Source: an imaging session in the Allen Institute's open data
# When a pattern vanishes, the visual cortex of a resting mouse often stalls for a moment

This mouse was shown a striped pattern on a steady beat, to find out whether its visual cortex notices when the beat is broken. The circuit's most striking habit turned out to be something else. A fifth of a second after the pattern disappeared, on nearly half of all repeats, activity dropped across two visual areas and every imaged depth at once. About a tenth of a second later it was back.

These pauses belonged to stillness and largely went away when the animal stirred. They interrupted cells in the middle of a visual response. They also ended in a rebound that arrived just as the next pattern was due, and that could easily be mistaken for anticipation.

## The circuit and the experiment

Primary visual cortex (V1) receives the eye's signals by way of the thalamus. It exchanges dense connections with its neighbour, the lateromedial area (LM). Both areas are active even without a stimulus, so anything the mouse sees acts on a network that is already running.

The animal was a four-month-old male whose neurons, excitatory and inhibitory alike, made a fast calcium indicator (jGCaMP8s) concentrated in the cell body. A two-photon microscope followed 885 cells in V1 and 1,054 in LM, 9.5 times a second for 73 minutes. Each area was imaged in four planes, from about 60 to 390 µm deep. Activity is given as ΔF/F, the percentage change in a cell's fluorescence, and ± marks a standard error. The mouse had no task. It could run on a disc but did so rarely: the disc turned for 13% of the session.

For 27 minutes one drifting grating appeared for 0.37 s, gave way to grey for 0.33 s, and appeared again. Occasionally it came early, came late or was left out. A later block showed the same grating at irregular intervals. Other blocks included 14 directions of drift, a continuously drifting grating, small patches and an abstract film. All measurements below come from this one session. Results from other work are named as such.

## What the cells did

### 1. Two areas pause together

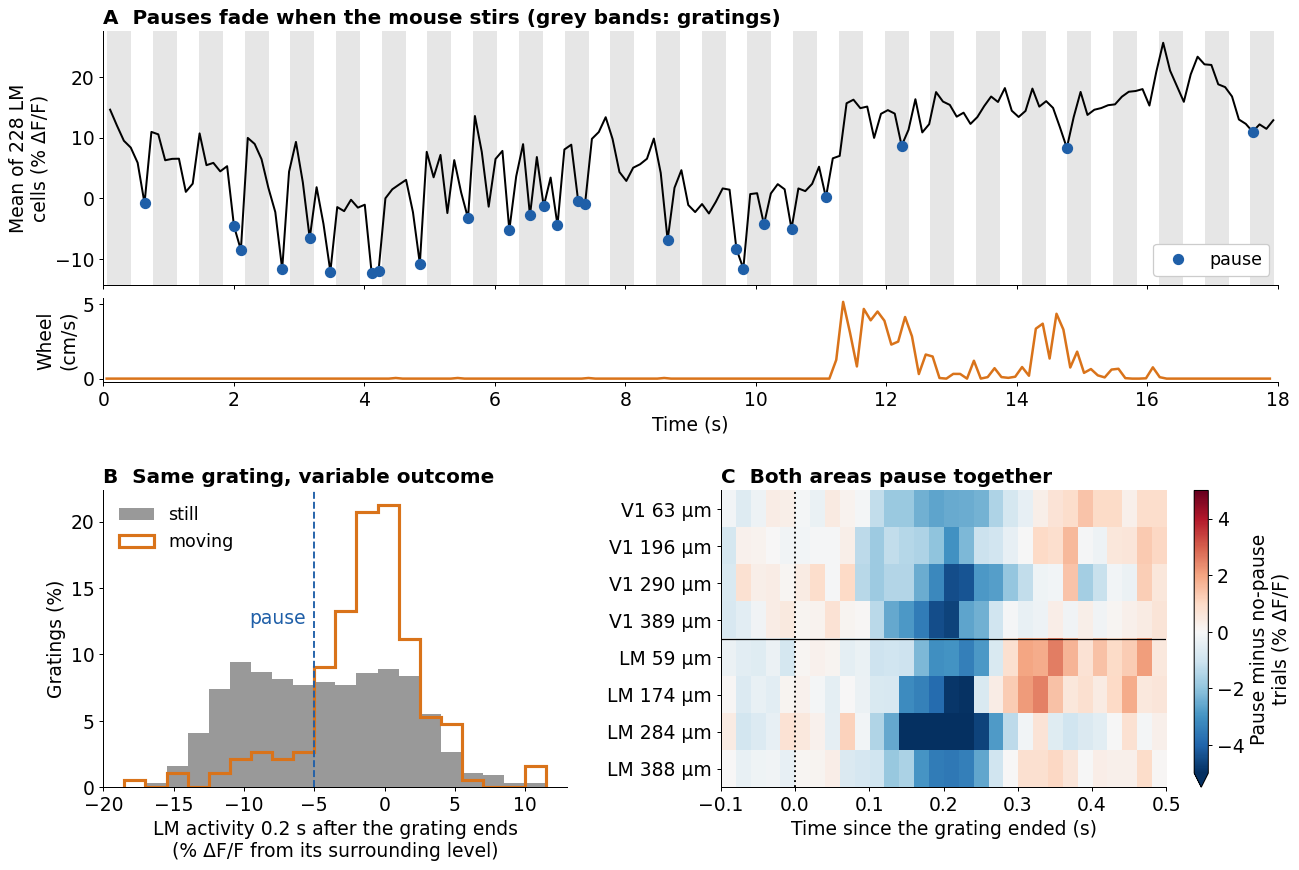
The pause was clearest among 228 LM cells at 284 µm (panel A). A pause here means that their average fell more than 5% ΔF/F below its level over the surrounding three seconds. With the mouse still, this followed the end of 46% of 1,697 identical gratings, and the start of 31%. When a grating was left out, a pause occurred at the matching moment after it would have ended on only 6% of occasions. Real changes on the screen therefore set the timing.

The same grating could have very different effects. Outcomes formed two broad, overlapping groups, one near no change and one near a 9% fall (panel B). A pause on one cycle said little about the next, raising the chance only from 44% to 49%.

The rest of the imaged cortex joined in. Of the 1,711 cells in the other seven planes, 71% fell further on pause trials than on other trials, and just six cells did the opposite. The dip ran from about 0.14 to 0.25 s after the grating ended (panel C). Its size in the four V1 planes followed its size in LM from trial to trial, with correlations of 0.45 to 0.72, against about 0.1 for mismatched trials. All eight planes reached their low point within about 50 ms, too close to name a leader.

Movement of the brain is an unlikely cause, because it would brighten some cells while dimming others. Pauses were equally common with larger and smaller eye movements. Glow from the surrounding tissue, the neuropil, does inflate the count of participating cells. But cell bodies dimmed 1.4 to 2.7 times as much as their surroundings, and 33% still took part after the whole surrounding signal was subtracted.

The pattern did not have to vanish. While a grating drifted continuously at varying speed, the still mouse's cortex paused 1.4 times a second, about as often as under the steady beat. These pauses often came in trains, about 0.2 s apart and up to nine in a row, and did not keep time with the passing stripes. In grey the trains died quickly: a second dip followed the first only 23–41% of the time, and after a second of grey, pauses had almost ceased.

The pause is therefore probably one trough of a rhythm near 5 Hz, in which the network briefly loses the excitation that keeps it going. Other work has described visually evoked 3–5 Hz swings of membrane potential that make V1 neurons less responsive (Einstein and colleagues, 2017). Rhythms in this range have been tied to the loop between thalamus and cortex (Nestvogel and McCormick, 2022). Calcium imaging cannot show whether the cells fell completely silent.

### 2. Stillness permits the pause, and the loss of a pattern triggers it best

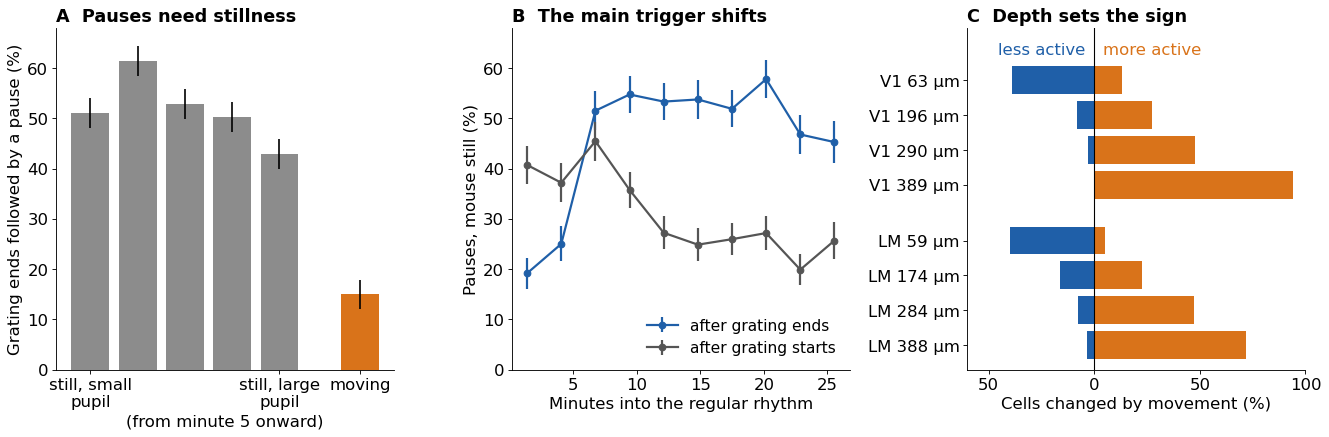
Once the regular rhythm had run for five minutes, the circuit paused after 52% of gratings in the still mouse and after 15% in the moving mouse (panel A). The tendency came back slowly. Across about ten bouts of movement, it stood at 24% in the first few seconds afterwards, 38% after 10–20 s, and 51% after 30–45 s. Pupil size, a common index of arousal, mattered less than movement did. Even with the widest pupils of stillness the rate was 43%. The rhythm studied by Einstein and colleagues was about equally likely at high and low arousal, so the two may not be identical.

Not every change on the screen was equally effective. The end of a stationary grating produced a pause 80% of the time (44 of 55), against 44% for drifting gratings in the same blocks. In a continuous stream of gratings, a switch to grey produced one 65% of the time, and a switch to another grating only 25%.

Pauses after the grating's end rose from 21% in the first five minutes to 52% thereafter (panel B). The step held at matched pupil size, but it came just as a spell of repeated running ended, so the animal may simply have settled. Pauses after the grating's start declined from 39% to about 25% by the end. Familiar stimuli are known to promote 5 Hz oscillations in V1 (Gao and colleagues, 2021). The varied gratings that opened the session already ended in a pause 41% of the time, though the mouse may have known them from earlier days.

A plausible mechanism is that removing a pattern sends one synchronous volley through the pathway, recruiting inhibition just as the sustained drive is withdrawn. A stationary pattern would adapt the same inputs throughout and so release a sharper volley. The slow return after movement suggests that a neuromodulator, perhaps acetylcholine or noradrenaline, protects the network for tens of seconds. Both ideas are guesses.

### 3. Around movement, the top of the cortex quietens and the cells beneath grow active

When the mouse began to move, which it did 28 times after a rest, a cell's response depended on its depth (panel C above). Among the 352 cells near 60 µm, 40% became less active and 8% more active. Among the 901 cells at 284–389 µm the balance was reversed, with 61% more active and 4% less. The planes in between were intermediate. V1 and LM showed the same gradient.

The deep cells did not simply gain by losing their pauses, because they still rose when the moments of pausing were left out. Subtracting all the surrounding glow cut the excited share of deep cells to 36%, but left the suppressed share of top cells at 39%. Top cells began to quieten one to two seconds before the disc turned, and were also quieter when the pupil widened without any movement, so arousal is probably involved.

The signal was widespread. Thirty randomly chosen cells ranked a moving second above a still one 90% of the time, and a hundred cells did so 97% of the time. One possible mechanism is that arousal strengthens thalamic drive to the middle layers while recruiting inhibition near the surface. The top planes may also hold a different mix of cell types, which this label cannot distinguish.

### 4. A pause interrupts a visual response, which then resumes

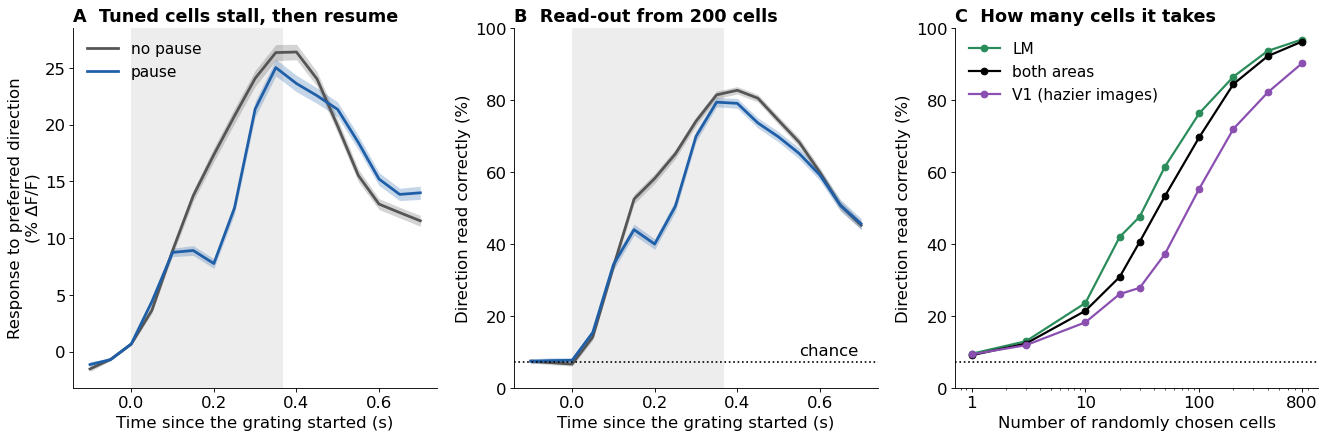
Pauses that followed a grating's start caught tuned cells in the act of responding (panel A). For the first 0.1 s, cells viewing their preferred direction rose identically on trials with and without a pause, to about 9% ΔF/F. Without a pause they went on to 17% at 0.2 s. With a pause they stalled at 8%. By 0.35 s they had almost caught up, at 25% against 26%. These cells lay outside the plane used to detect the pause.

The information they carried stalled too (panel B). At 0.2 s, 200 random cells identified which of 14 directions was on the screen on 58% of held-out trials without a pause, and on 40% with one. Chance was 7%. At 0.35 s the scores were 81% and 79%. The pause thus delayed the message by up to a tenth of a second and left its content nearly intact. The equal early responses suggest that the input arrived normally and was interrupted afterwards. Because the grating was still on the screen, fresh input could account for the recovery.

Over a whole response, direction was read correctly 21% of the time from 10 random cells, 53% from 50, 70% from 100 and 92% from 400 (panel C). All cells together reached 98%. A hundred LM cells beat a hundred V1 cells, 76% to 55%, but the V1 images were much hazier, so this is no evidence of a better code in LM.

### 5. The rebound looks like anticipation

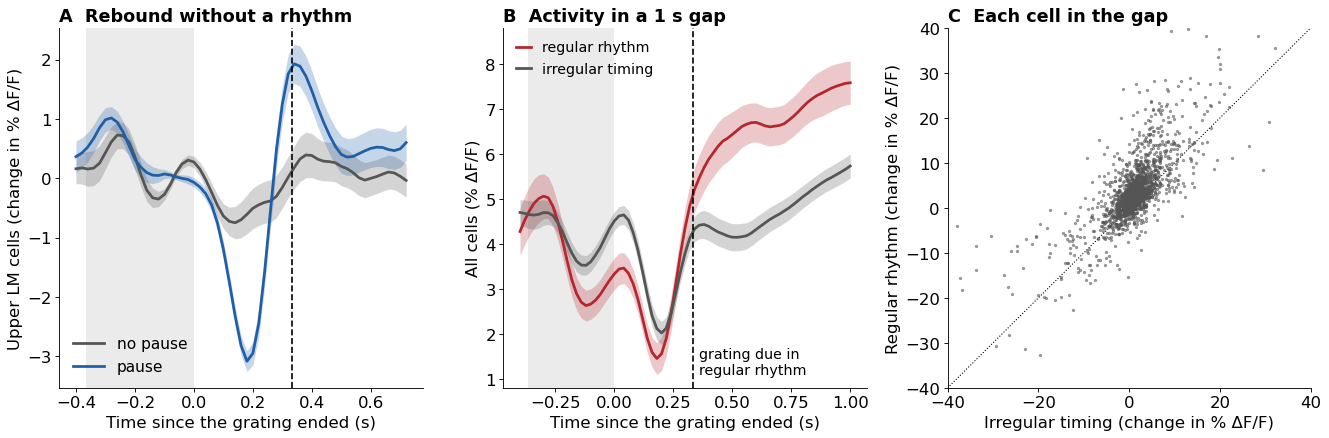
In the regular rhythm, population activity climbed steeply just before each grating, as though the cells knew it was coming. Recovery from the pause explains much of the steepness. Activity climbed by about 5% ΔF/F after a pause and by 2% without one, although it reached the same level either way.

Cells in the two upper LM planes overshot as they emerged from a pause, while most other planes merely recovered. The overshoot appeared even in the irregular block, in gaps where no grating arrived (panel A). It peaked 0.34 s after the previous grating ended, at 1.9% ΔF/F, against 0.2% at the same moment without a pause. The grey interval of the regular rhythm happened to last 0.33 s.

The rebound therefore depended on what the network had just done, and needed no ongoing beat. Release from inhibition is one possible cause. A trace left by the earlier regular block cannot be wholly excluded. A rhythm with a different interval would settle the matter, because a rebound should stay put while an expectation should move.

### 6. An empty gap evokes more activity after steady repetition of one grating

One result does fit the idea of expectation. When the grey lasted a full second in the regular rhythm, average activity rose by 3.4 ± 0.4% ΔF/F from its level during the preceding grating. Over the same stretch of grey in the irregular block it rose by only 0.6 ± 0.3% (62 and 102 gaps, mouse still). Part of this came from a lower starting point, but the level reached was also higher, 6.9% against 4.8% (panel B). In all, 374 cells, or 19%, rose significantly more in the regular rhythm, and 25 rose less. The difference survived subtracting the neuropil, and allowing for pupil size, starting level and the two preceding intervals.

Several observations argue against a dedicated error signal. Cells behaved much alike in both settings, with a correlation of 0.76 across the population (panel C). The rise was fully present in the first five minutes and did not grow with practice. It was small, 1.1 ± 0.5%, in blocks that kept the same beat but varied the direction. The pupil did not widen. Early or late gratings evoked no population surge. A late one cancelled the extra activity, leaving much the same level as in the irregular block (4.4% against 4.0%).

Other studies interpret such ramps as activity unfolding from the last stimulus. Nitzan and Buzsáki (2025) found that visual cortical firing ramps straight through an omitted image. Huang and colleagues (2026) found nearly identical responses in predictable and irregular settings. The gaps in this mouse depart from that second result. My guess is that dense repetition of one grating builds up a suppression, and that a long gap releases it. But the irregular block came only once, later in the session, so expectation, slow adaptation and the passage of time cannot be separated.

### 7. The repeated grating drives a minority, in a fixed order and at reduced strength

The repeated grating was more often a brake than a drive. Only 11% of cells were more active during it than at the end of a long grey gap, while 53% were less active. With all surrounding glow subtracted the shares were 15% and 35%. A pattern that fills the screen probably recruits strong surround inhibition, leaving only the best-matched cells active.

Those cells responded in a dependable sequence. Among 155 well-driven cells, about three in ten reached half their peak within 120 ms. The rest were spread over the following 300 ms or so, with a median of 230 ms for the whole group. The order was nearly identical on alternate trials (rank correlation 0.96) and persisted under irregular timing (0.77). V1 did not lead LM. The grating always started in the same position, so the order probably reflects when a stripe reached each cell's receptive field, and need not imply a chain of cells exciting one another.

Repetition more than halved the response. Cells identified beforehand answered this grating with about 14% ΔF/F when it was one direction among many, but with 5.4% in the first five minutes of repetition. When the directions were mixed again they gave about 20%, which points to adaptation to the repeated stimulus. The loss did not deepen over two thousand repeats: the response crept up to 8.9% by the last five minutes. This growth is not clear evidence of learning. Selective responses to the other directions also grew, by a median of 1.3 times against 1.5 for the repeated one. A general change in state, or the roughly 10 µm drift in focus, could contribute.

### 8. Few cells ignore everything, and they are concentrated near the surface

Only 129 cells, or 7%, showed no reliable preference for a direction, a position or a moment in the film. They made up 20% of the top planes and 4% of the deeper ones. Likewise, 38% of top cells distinguished directions, against 77% of those below. O'Herron and colleagues (2020) reported a similar near doubling of responsiveness from upper layer 2 to layer 4. Distance from the main thalamic input may contribute, although the unselective share rose again, to about 13%, in the deepest LM plane.

Even these cells were not cut off. Together they gave a faint read-out of direction, 12% against a chance level of 7%. And 59% of them dipped with the pause, or about half that share once the surrounding glow was subtracted.

## What this adds up to

In this resting mouse, a visual event had two effects. It drove a selective minority of cells, in a reproducible order. It could also tip the wider network into a shared pause, probably one cycle of a rhythm near 5 Hz, with a chance set by the kind of event and by how recently the animal had moved. The pause briefly held up the selective message, and its rebound produced activity that seemed timed to the future but followed from the past. The extra activity in gaps that broke the rhythm remains a candidate for true expectation, though one session cannot separate it from slow adaptation.

